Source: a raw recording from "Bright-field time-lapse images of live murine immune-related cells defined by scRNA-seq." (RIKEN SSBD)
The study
The depositors filmed single live mouse cells in bright field, then isolated each with an automated cell picker and profiled it by single-cell RNA sequencing, which gave each cell its type. One set covers three cell lines (T cell, leukemia, hematopoietic progenitor), apparently imaged as a mixture (inferred from the file name); the other covers primary blood CD4+ T, CD8+ T and B cells.

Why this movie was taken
It is one of many recordings in a collection linking label-free images to sequencing-defined cell type; it was not chosen for any event. It shows one cell assigned to the T cell line. Greyscale transmitted light, Nikon Ti2-E, 20x objective, one focal plane; brightness is optical contrast and depends on focus, not a reporter. 30 frames, 1 min apart, 0 to 29 min. The field is a 32 x 32 µm crop, enlarged 4x (0.08 µm per pixel as shown), so fine detail is interpolated. The crop appears to be re-centred on the cell in each frame (inferred), so travel across the dish cannot be read. No treatment or control is recorded; medium, temperature and substrate are unknown.

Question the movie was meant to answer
What do the outline, size and internal texture of a single live cell of this type look like in bright field, and do they change over 29 min?

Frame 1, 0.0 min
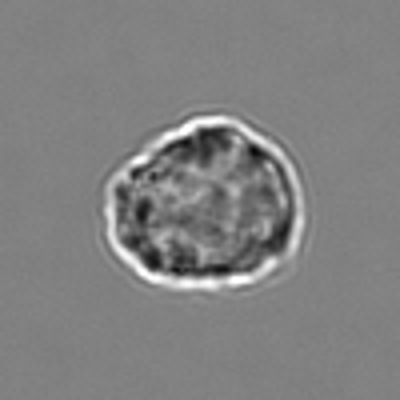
This is a single living mouse lymphoid cell, later assigned to the T cell line by its transcriptome. It spans roughly 15.5 by 13 µm, about twice the 6-8 µm diameter usual for a resting mouse T cell (resting human T cells, at about 209 µm³, are near 7 µm across; PMC10225623), as expected for a cycling, blast-like line that keeps growing and dividing. In such cells a large nucleus fills most of the volume, and mitochondria, vesicles and Golgi share the thin surrounding cytoplasm. Beneath the membrane, an actomyosin cortex sets the shape: its tension rounds the cell, while local actin assembly or cortical weakening pushes out ruffles or blebs.

Contrast here comes from refractive index and focus, so no molecule is identified. The cell is intact, with a continuous, sharply refracting margin. It is not a perfect sphere: one side narrows into a blunt shoulder and the edge is gently faceted, suggesting uneven cortical tension or weak adhesion, though not a clear leading edge and uropod. The smoother central region is probably nucleus, and the coarse granules crowded at the periphery, especially in the shoulder, are probably organelles. No condensed chromosome plate or cleavage furrow is evident, so interphase is likely.

The following 29 minutes test whether this outline, size and texture are stable traits or are constantly remodelled.

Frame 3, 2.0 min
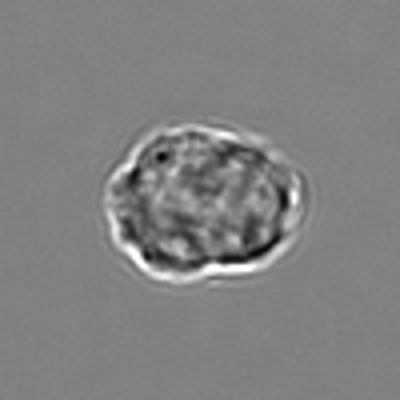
The cell is actively remodelling its cortex: within two minutes the gently faceted outline has become lobed. At 1 min it has flattened on one side but keeps an almost continuous margin. By 2 min shallow clefts separate the lobes, the shoulder end has become a thin-edged, granule-filled lobe, and at the opposite end a pale, granule-poor rim lies beyond the dark granular edge.

That rim is probably a thin protrusion, either a bleb, where membrane lifts off a locally weakened cortex, or an actin-driven ruffle. Organelle exclusion fits both, and sampling once a minute is too slow to tell them apart, since blebs in other cells expand for only about 10-30 s (PMC4632591). The clefts suggest locally stronger actomyosin contraction, although they may simply lie between bulging lobes.

The length holds near 15.5 µm while the width falls by about 1 µm. That fits a shape change or slight rolling better than volume loss, and because the margin also dims along much of the edge at 2 min, a change of focus may contribute. The granules are rearranged throughout, and a compact one, perhaps a vesicle or lipid droplet, now stands out near the margin; movement or refocusing could explain it.

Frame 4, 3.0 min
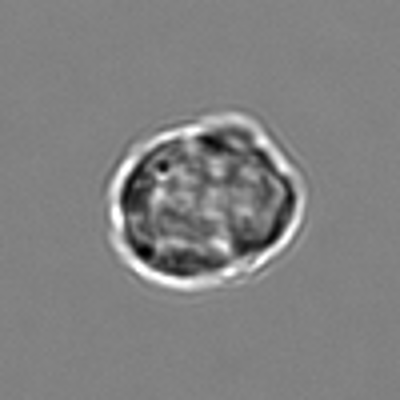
The cell has moved its protrusive activity to a new site within a minute and rounded up elsewhere. The pale rim at the end opposite the original shoulder is gone, replaced there by a continuous refractile margin, and the lobes on the shoulder side have smoothed out. A new blunt cap, about 5 µm across and 1 µm high, now bulges from one flank. A dark band crosses its base, which could be cortex left behind as membrane lifted off, favouring a bleb, though displaced organelles would look similar. The smoothing elsewhere suggests that cortical tension has evened out, probably as earlier protrusions were pulled back.

The width has recovered by nearly 1 µm with the length nearly unchanged, supporting the earlier reading of shape change over volume loss. A shallow notch with a doubled edge interrupts the opposite flank, about 2 µm along the margin from the notch seen there a minute earlier. If it is the same notch, it has moved the same way round the cell as the compact granule, by about 20° against 10°, so the cell has probably turned slightly in the plane of view. The granule stays near the margin and moves under 1 µm, so it is probably a real organelle or inclusion, and a large roll is unlikely.

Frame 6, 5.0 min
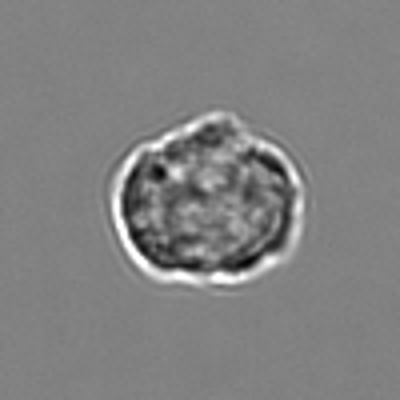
The cell keeps protruding from the same flank, turning the blunt cap into a broader, pointed lobe that granular cytoplasm now occupies. At 4 min the cap had narrowed to a small peak above a nearly continuous dark band. By 5 min the lobe spans about 8 µm at its base and stands roughly 2 µm high, flanked by shallow notches, and the band is interrupted beneath it. A second protrusion came and went meanwhile: at 4 min a pale blister about 3 µm long broke the margin at the shoulder end, outside an intact dark band, and by 5 min a thick, smooth margin has replaced it.

Into the larger lobe, cytoplasm has probably moved outward as the barrier at its base opened. If the band was old cortex, it may have been dismantled while new cortex formed under the raised membrane, as happens in blebs of other cells. Actin-driven extension, or a change in which part of the lobe is in focus, remains possible. The persistence and granules weaken the case for a simple, clear bleb, although a second bleb at the same weak spot would fit too.

The opposite flank has become scalloped, while the overall span stays near 15 by 14 µm. The compact granule holds its place near the margin, arguing against a large roll.

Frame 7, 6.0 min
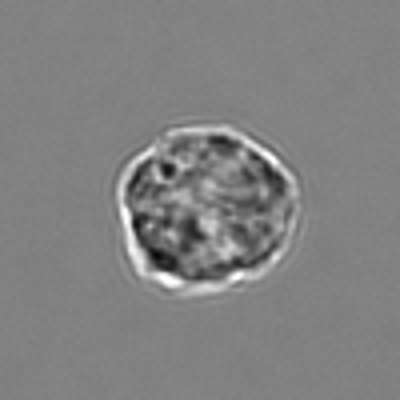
The cell has largely pulled in the pointed lobe within a minute, leaving a low, flat-topped rise about 5 µm wide with a small notch at one edge. Dark granular material still lies just under the flattened membrane, so the lobe was probably reabsorbed with its contents as actomyosin contracted beneath it. That fits bleb retraction after a new cortex forms, although a collapsing actin ruffle would look similar.

Cortical tension has not become even: the side running away from the compact granule has straightened to a blunt corner, and a shallow bulge about 6 µm wide has formed between two indentations on the flank opposite the old lobe. Cytoplasm displaced by contraction may have pushed out there, but the flank was already scalloped.

The outline has shrunk to about 14.5 by 13.5 µm. Retraction and some thickening out of plane probably contribute, but the margin has also thinned and dimmed around much of the cell, so part of the change is probably focus and volume loss cannot be inferred. The compact granule stays near the margin, while the interior is patchier, from organelle rearrangement or the same focus shift.

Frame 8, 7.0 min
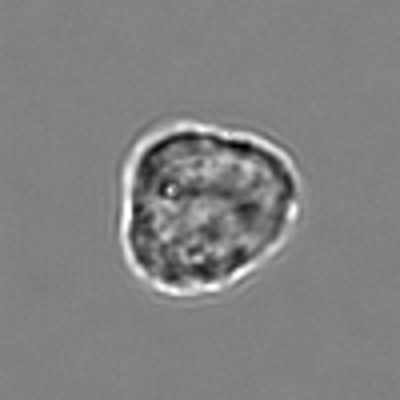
The cell has smoothed most of its surface within a minute, replacing the scalloped outline with a rounded triangle that tapers at one end. The notch beside the old lobe has filled out into a broad curve, and the shallow bulge on the opposite flank has given way to a nearly straight side. Cortical tension has probably become more even as the membrane was drawn back onto a contractile cortex. Only a faint dip remains where the lobe stood, along with a small kink near the tapered end. The taper alone does not establish a front and rear.

With the span still near 14 by 14 µm, this again looks like redistribution rather than net growth or shrinkage.

A compact granule, probably the same one, now lies about 3.5 µm from the nearest margin instead of 2 µm, and its dark centre has turned bright. That reversal suggests a changed height relative to focus, through organelle movement, partial rolling or refocusing. Its steady position no longer argues against rolling, and the changed interior texture cannot be credited to organelle movement alone.

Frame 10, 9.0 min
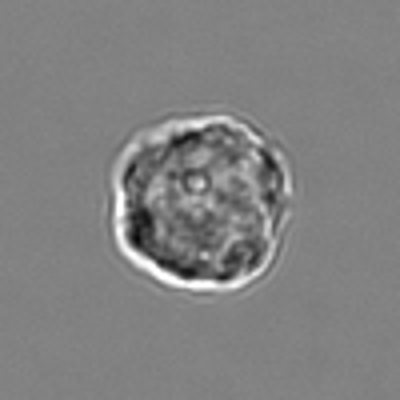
The cell has resumed protruding, now from the end that had tapered and from the flank nearest the compact granule. The taper was gone by 8 min, so it was not a stable front or rear. A pale rim appeared between the old lobe's dip and the former tip, with an inner bright line setting off a dark pocket near the tip. By 9 min this has become a thin crescent, and a broader pale rim lies outside a dark band on the granule's flank.

The doubled edges probably mark cortex or cytoplasm beneath raised membrane, as in shallow blebs, but ruffles or overlapping folds could look alike. The span stays near 14 by 14 µm, so overall growth is not evident.

The compact granule barely moved by 8 min, then shifted to about 5 µm from the nearest margin, with a wider ring. Rolling is now more likely, although intracellular movement remains possible. Several bright inclusions that stood out at 8 min have largely faded, probably by leaving focus.

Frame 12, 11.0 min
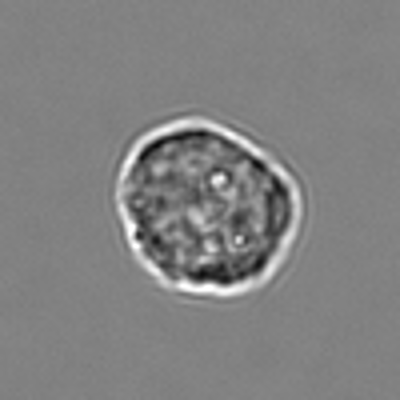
The cell has drawn in or filled both shallow protrusions and restored a nearly continuous margin. By 10 min the pale rim on the granule's flank has given way to a sharp corner between two straightened sides. At the formerly tapered end, the crescent has filled out into a granular cap about 6-7 µm wide, bounded by two breaks in the bright edge. By 11 min the corner has rounded, the breaks have closed and only a narrow lens-shaped pocket lies beneath the cap's membrane. Cytoplasm probably entered the cap while new cortex formed under it, as in bleb recovery elsewhere. A focus shift could also thicken the rim.

The cell lengthened to about 15 µm, then eased back to 14.5 by 14 µm, so it shows no clear net growth.

The compact granule and a second bright inclusion, probably the same pair throughout, both shifted toward the cap, mostly in the first minute. They lie on opposite sides of the cell's centre, so simple in-plane spinning does not fit; rolling or cytoplasmic flow toward the cap does.

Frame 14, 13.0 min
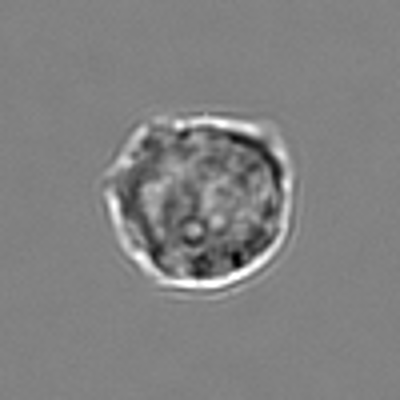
The cell has started another round of protrusion, and its sites differ in how long they last. By 12 min a granular lobe about 6 µm wide and 1.5 µm high has risen on the flank the compact granule had lain nearest, and the cap's lens-shaped pocket is gone. A small pale blister also breaks the margin opposite the cap. By 13 min the lobe has flattened and a pale rim lies outside a dark band between the lobe and cap sites. The blister's side has not recovered: a pale strip some 5-6 µm long now separates its outer margin from a dark inner band, ending in a pointed corner. Beyond that corner, toward the old lobe, is a granular facet about 6 µm long between two breaks in the edge, much like the cap at 10 min. Repeated local cortical weakening and repair could drive this, with the blister spreading as more membrane lifts off, though sheet-like ruffling could also.

The compact granule, if it is the same one, moved over 2 µm in each minute, away from the new lobe, while the second inclusion hardly moved by 12 min. Flow toward the cap alone therefore no longer explains its path. Rolling fits, since structures near the edge shift less in projection, but organelle transport remains possible. The span, about 15 by 14 µm, shows no clear growth.

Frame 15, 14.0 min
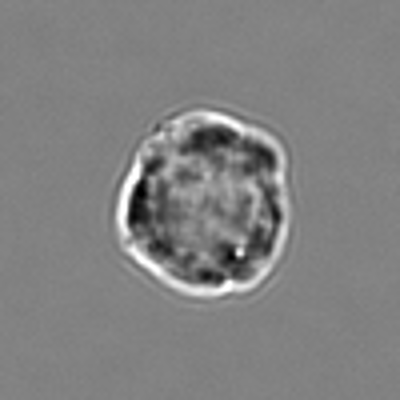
The cell has pulled in its pointed corner and pushed out elsewhere. It is only about 7% longer than wide before and after, so the swing of its slight long axis, by some 70°, reflects exchanged bulges rather than a turned polarity. The corner and the double-edged strip beside it are now a smooth, thick margin over a dark crescent. The pale rim between the old lobe and cap sites has become a rounded lobe set off by two shallow notches, with dark granular material inside and the band broken up. This repeats the sequence of a raised edge followed by cytoplasmic filling, so the rim was probably a real protrusion rather than a purely optical one; a bleb fits, and so does a ruffle that thickened. Between the retracted corner and a newly domed flank, the edge is ragged and pale for about 4 µm, probably small blebs, a ruffle or folded membrane left by contraction.

The span, about 14.5 by 13.5 µm, again argues against growth.

Dark granules now ring a smoother centre, consistent with a nucleus surrounded by organelles. The compact granule is no longer recognisable. A tiny bright spot lies within about 0.3 µm of where the second inclusion was at 12 min, so it is probably that inclusion, which may have appeared dark at 13 min as it passed through focus.

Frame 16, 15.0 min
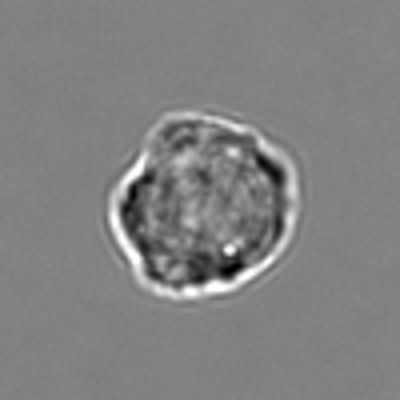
The cell has turned the ragged, pale stretch of its edge, together with the domed flank next to it, into one smooth, thin-margined lobe about 9 µm wide, bounded by a notch at each end. Dark arcs now curve beneath its membrane at the formerly ragged end. They may be old cortex or folded membrane left inside as a bleb expanded or small blebs merged, although a ruffle seen at a new focal height could look alike. The earlier guess that the ragged edge was left by contraction is therefore weakened, since it may have been a protrusion starting.

The neighbouring lobe has smoothed into a broad curve, while another bulge has formed on the opposite side beside a new indentation. The span is now about 15 by 14.5 µm and the projected area some 5% larger, probably from flattening, protrusion or focus rather than growth in one minute.

The bright spot persists, larger and less than 1 µm away, so it is a real inclusion and probably still the second of the earlier pair. Another bright spot has appeared across the cell, but it cannot be matched to the compact granule. The dark granules ringing the centre are less continuous, so rolling or refocusing remains likely.

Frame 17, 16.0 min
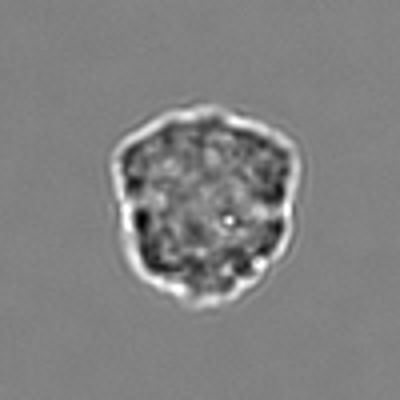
The cell has absorbed the thin-margined lobe into a broad, angular shoulder: its bounding notches have filled out, the arcs beneath its membrane are gone and granular cytoplasm reaches the edge. That fits a bleb filling as new cortex replaces the old, although refocusing could also erase the arcs. A granular cap about 4-5 µm wide now bulges from the opposite end between two breaks in the bright margin, probably the next weak patch of cortex.

Both flanks between these ends have drawn in slightly, and a pale gap interrupts the dark peripheral granules at each. Local actomyosin contraction there could push cytoplasm toward both ends, in keeping with the lengthening to nearly 16 µm. Redistribution in the plane is not the whole story, because the projected area has also risen by about 7% to its largest so far; the cell has probably flattened as well, with focus a possible contributor. The waist is too shallow and new to call a cleavage furrow.

One bright inclusion now lies about 2.4 µm inward of the persistent spot's former place and another at the margin, about as far from it. Either could be that spot, so its path is uncertain.

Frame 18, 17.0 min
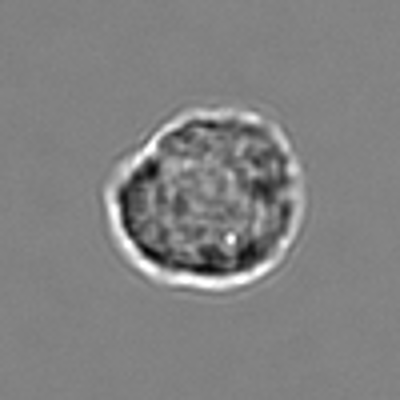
The cell has undone its waist within a minute, pulling in the granular cap and spreading sideways. The indented flank nearest the bright inclusions now curves outward, and the other ends in a blunt, tapered shoulder beside a nearly straight side. The cap site is a smooth, thick margin over a dark band, so contraction of a rebuilt cortex probably returned cytoplasm to the cell body. A shortening of about 1.5 µm along the old axis and widening of about 1 µm across it fit redistribution, although rolling could contribute. The waist was therefore transient, with no sign of progressive cleavage.

The outward-curving flank has a thinner, beaded margin, and a faint pale strip lies outside the shoulder's edge. Either may be newly raised membrane, or margin leaving focus.

One bright inclusion remains, probably the inner one, shifted about 1.5 µm toward the former cap; the marginal one has disappeared, probably out of focus. The dark peripheral granules are redistributed too, so rolling or refocusing remains likely.

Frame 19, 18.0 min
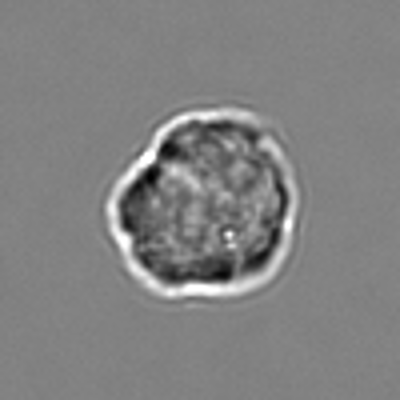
The cell has firmed up its outward-curving flank while pinching the side beside the shoulder. That flank's thin, beaded margin is now mostly continuous over a dark band, which fits rebuilt cortex drawing raised membrane back, although a return to focus would look similar. Near its far end, a pale pocket about 2-3 µm long lies inside a faint outer edge, possibly the next shallow bleb or a membrane fold.

The formerly straight side now has a notch between two dark granular patches, and a smaller dent has formed on the shoulder's other side. Local actomyosin contraction could produce both, but so could bulging of the neighbouring membrane. A pale streak runs inward from the notch and may be a fold or nuclear edge; the notch is one-sided, so it gives no support for cleavage.

The span is now about 15 by 15 µm, slightly narrower across the flanks and longer toward the former cap, which again fits redistribution. The bright inclusion has barely moved, and a fainter spot now lies within 1 µm of it. Large rolling is therefore less likely during this minute.

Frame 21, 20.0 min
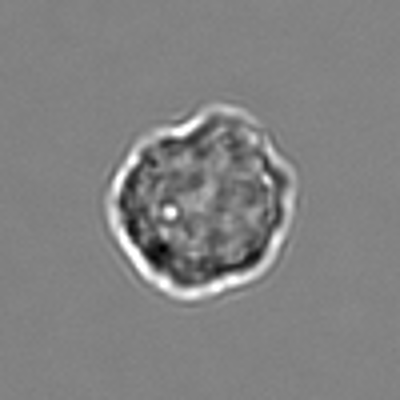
The cell has begun another round of local protrusion and recovery. By 19 min, thin-edged granular lobes bulge beyond the one-sided notch and on the former shoulder. By 20 min the shoulder lobe, about 4 µm long, has become a smooth, thick margin, probably because rebuilt cortex pulled it in. The lobe beyond the notch is narrower and higher.

Where the pale pocket lay, the outward-curving flank acquires doubled edges, then a small bulge with a beaded bright line beneath its outer margin. This supports the pocket being a starting bleb, with old cortex left inside, although a fold or ruffle could look alike. The notch and the indentation beside this bulge flank one lobe rather than girdle the cell, so cleavage remains unsupported.

If it is the same one, the bright inclusion moved about 3.5 then 3 µm along an arc. The notch shifted the same way but less, suggesting rotation or rolling with some internal flow. The span, still about 15 by 15 µm, shows no growth.

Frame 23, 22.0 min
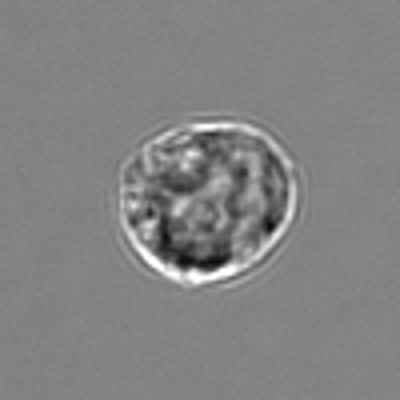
The cell has drawn in its lobes and reached its smoothest outline so far, at 21 min, and it stays nearly as smooth at 22 min. Both lobes and the one-sided notch are gone by 21 min, so cleavage remains unsupported, probably because a more evenly tensed cortex drew the membrane in. Protrusion has not stopped: a break in the opposite margin at 21 min, with a faint edge outside it, is only a small kink by 22 min. On the side nearest the bright inclusion, a thin-edged, granule-filled bulge now lies beyond an inner bright line, perhaps old cortex inside a filling bleb, or a fold.

The span falls from about 15 by 15 to 14 by 13 µm. Most of the drop comes in the last minute, as the bright margin also thins markedly and new outer fringes appear, so changed focus probably accounts for much of it. Rounding into a taller shape could add to it; volume loss cannot be inferred.

The inclusion moved under 1 µm and its ring widened by 21 min, then vanished, probably out of focus. The coarser interior, with rounded, dark-edged bodies, may show a different level of nucleus and organelles.

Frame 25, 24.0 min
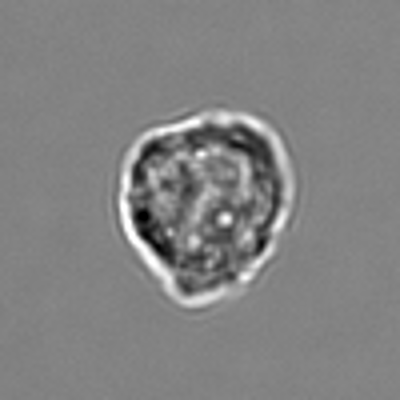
The cell has broken its rounded state with a new tapered lobe, again within about a minute. By 23 min the bulge with an inner bright line is becoming a thicker margin, while a pale, granule-poor crescent has lifted outside the bright edge roughly 60° further round. By 24 min that stretch has straightened, and a blunt lobe about 5-6 µm wide and 2 µm high, filled with granules, projects beside and partly over the crescent's site. Pressurised cytoplasm has probably entered raised membrane, as in a filling bleb, though actin-driven extension remains possible. One minute of taper does not establish polarity.

The length rises to about 15.5 µm at a width near 14 µm, and the margin has thickened again, so the earlier shrinkage was probably focus or rounding, not volume loss.

A bright inclusion reappears at 23 min, but its identity with the lost one is unproven. It and a dark body near the margin then shift together by about 1 µm away from the lobe, perhaps partly through re-centring, so large rolling is unlikely in this minute. Dark granules again border a smoother centre, probably nucleus.

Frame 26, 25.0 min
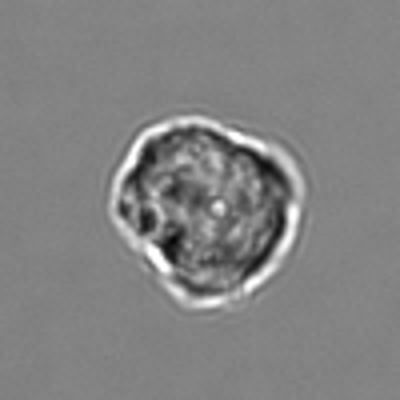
The cell has absorbed its tapered lobe into a broad, rounded end and raised a new lobe on the flank beside the dark body. The old lobe has not simply been withdrawn: its tip stays about as far out, while the side next to it has filled with granular cytoplasm, so the body has probably widened around it. The taper was therefore transient, not a lasting front or rear.

The new lobe, about 6-7 µm wide and 1 µm high, has a thin margin and ends at a notch with a thick, bright edge. Dark patches inside are separated by pale arcs, perhaps old cortex or folded membrane around entering cytoplasm, as in a filling bleb; organelles or an actin ruffle could look similar. Opposite it, the margin has flattened beside a thinner-edged shoulder.

The span is about 15.5 by 15 µm, so the cell is broader in projection, probably from protrusion or flattening. The bright inclusion moved roughly 1 µm while the probable dark body barely moved, so re-centring alone cannot explain it; internal flow or slight rolling could.

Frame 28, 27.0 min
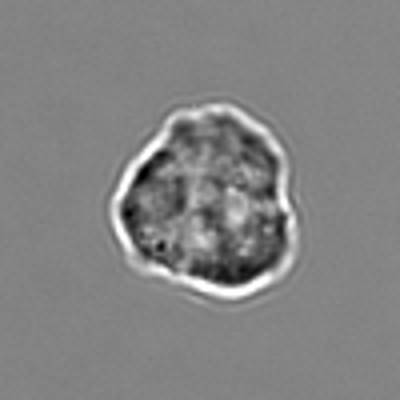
The cell has cycled protrusion from one end to the other in two minutes. By 26 min the flank lobe has smoothed out, and the broad end holding the former tapered lobe bulges as a thin-margined, granule-filled lobe about 9-10 µm across its base, beyond a dark inner band. By 27 min that end has a thick, continuous margin over a dark band, probably because rebuilt cortex contracted there. A granular cap now projects from the opposite end, where the margin was already interrupted at 26 min, which suggests locally weakened cortex yielding to displaced cytoplasm. An actin ruffle or partial rolling could contribute.

One side has drawn in between the two ends, leaving a rounded, three-cornered outline. This one-sided dent gives no support for cleavage, and the roughly 15 by 15.5 µm span shows no growth.

The bright inclusion shifts less than 0.5 µm and brightens by 26 min, then is no longer recognisable. The interior turns patchier at the same time, so rolling or refocusing probably hid the inclusion; its loss cannot be inferred.

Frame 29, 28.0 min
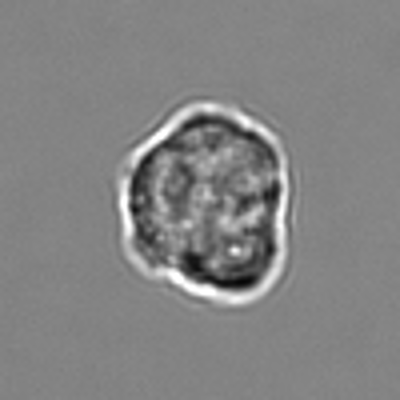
The cell has pulled its new cap into a smooth dome and squeezed inward across its width, while a new weak patch appears beside the opposite end. The cap's flat, interrupted top is now a continuous margin over a dark band, the recovery seen at earlier protrusions, probably as rebuilt cortex contracted. The span goes from about 15 by 15.5 to 13.5 by 16 µm, so cytoplasm was probably pushed lengthwise, with no evidence of volume loss; rolling could contribute.

Next to the opposite end, a dimmer-edged, finely granular lobe about 3-4 µm long now ends at a notch with a thick, bright edge. It is probably a filling bleb, though a ruffle or folded membrane could look alike. The one-sided dent has become shallower, again arguing against cleavage.

A bright inclusion stands out within 1 µm of a fainter spot at 27 min, while a compact dark granule near the new lobe has vanished. Both probably changed height relative to focus, so neither shows organelle gain or loss.

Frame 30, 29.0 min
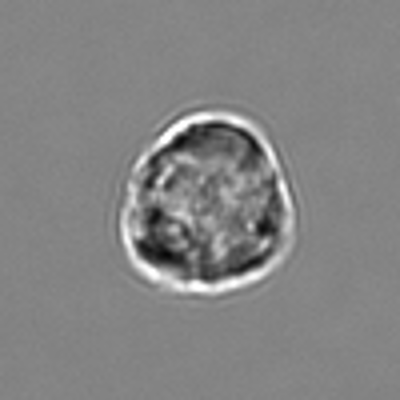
The cell ends the recording by drawing in its newest lobe and shortening into a smooth, blunt triangle. The lobe's finely granular edge and bounding notch have become a continuous bright margin over a dark band, the recovery expected if rebuilt cortex contracted there. The one-sided dent is now filled out, so cleavage remains unsupported. The span falls from about 13.5 by 16 to 14 by 14.5 µm, probably through rounding or rolling; volume loss cannot be inferred.

Cortical tension is still uneven: one flank has a dim, beaded margin with pale space inside it, and the corner across the cell is also dim-edged. Either may be a starting bleb or margin out of focus. The bright inclusion cannot be matched to a dark-ringed body or a smaller spot.

Over 29 min, overall size stays near 13-16 µm while outline and texture change every minute, without lasting polarity, division or visible collapse. Repeated local protrusion and recovery is what the movie shows. Blebbing would fit the speed, but many protrusions were low, flat-sided, ragged or full of granules rather than smooth and clear, and T cells normally protrude by Arp2/3-dependent lamellipodia, blebbing mainly when Arp2/3 is reduced (PMC7028084). Blebs and ruffles therefore both remain open.

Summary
This T-line cell keeps remodelling its edge: stretches of the margin push out locally and then recover. Protrusions appeared within a minute and usually filled or withdrew over the next one or two; the outline still partly resembles itself a minute later, but hardly at all after three. A blunt cap at 3 min became a granule-filled lobe by 5 min and was largely drawn in by 6 min. A ragged edge at 14 min became a thin-margined lobe about 9 µm wide at 15 min, with dark arcs beneath its membrane, and filled out by 16 min. The cell was smoothest at 21-22 min, protruded again by 24 min, moved its activity between opposite ends at 26-27 min and ended as a blunt triangle at 29 min.

Two mechanisms fit. In blebbing, membrane lifts off weakened cortex, cytoplasm enters, and new cortex contracts; elsewhere expansion takes 10-30 s and retraction 1-2 min (PMC4632591), which suits this timing. But many protrusions here were low, flat-sided, ragged or granular, and T cells normally protrude by Arp2/3-dependent lamellipodia (PMC7028084), so actin ruffling is about as likely. One frame a minute without an actin marker cannot decide. Inclusions shifted by up to about 3.5 µm a minute, so the interior flowed, the cell rolled, or both. No lasting polarity, division or collapse appeared.

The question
The movie answers partly. The cell has a sharply refracting margin, is usually 13-16 µm across, and holds coarse granules often crowded around a smoother centre, probably the nucleus (clearest at 14 and 24 min). Its outline changes every minute: faceted at 0, a rounded triangle at 7, lobed at 15, smooth and slightly oval at 22 and a blunt triangle at 29 min. Projected area varies by about 10% either way without a clear trend, and it is smallest when the bright margin is thinnest (6 and 22 min), so part of the variation is focus; one focal plane cannot give volume. Texture also changes, yet rolling and refocusing cannot be separated from organelle movement. Three other cells of the line in the same collection are of similar size but behave differently: one stays a smooth disc for 29 min, one is faceted and shifts its bulges much like this cell, and one is drawn out, with a tapered or ruffled end in most frames. Size may therefore be typical of the line, whereas outline behaviour is not a fixed trait.

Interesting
1. Protrusions arose all around the edge, sometimes on opposite sides in succession (16-17 and 26-27 min). Contraction at one site may push cytoplasm out through weak cortex elsewhere. I am fairly sure the sites change, but unsure they are coupled. Fast imaging of membrane and F-actin, with and without myosin II or Arp2/3 inhibition, would test this and separate blebs from ruffles.

2. Dark bands or arcs lay beneath several new lobes (3, 15 and 26 min), and some disappeared as granules filled the lobe. They could be old cortex being dismantled. Confidence is low, because folds, ruffles, organelles or focus could look alike. A cortical actin reporter with confocal stacks would show whether a cortical scar remains and a new cortex forms.

3. The cell protruded for 29 min without establishing a front, although another cell of the line became elongated, so the line can polarise. Weak attachment, cell-cycle stage, or stress or handling could explain the difference; confidence in any cause is low. A bright spot in the smooth, round cell also appeared to move several µm in a minute, so inclusion movement does not seem to need protrusion. Compare adhesive and non-adhesive substrates, add a viability dye and caspase reporter, and film longer.

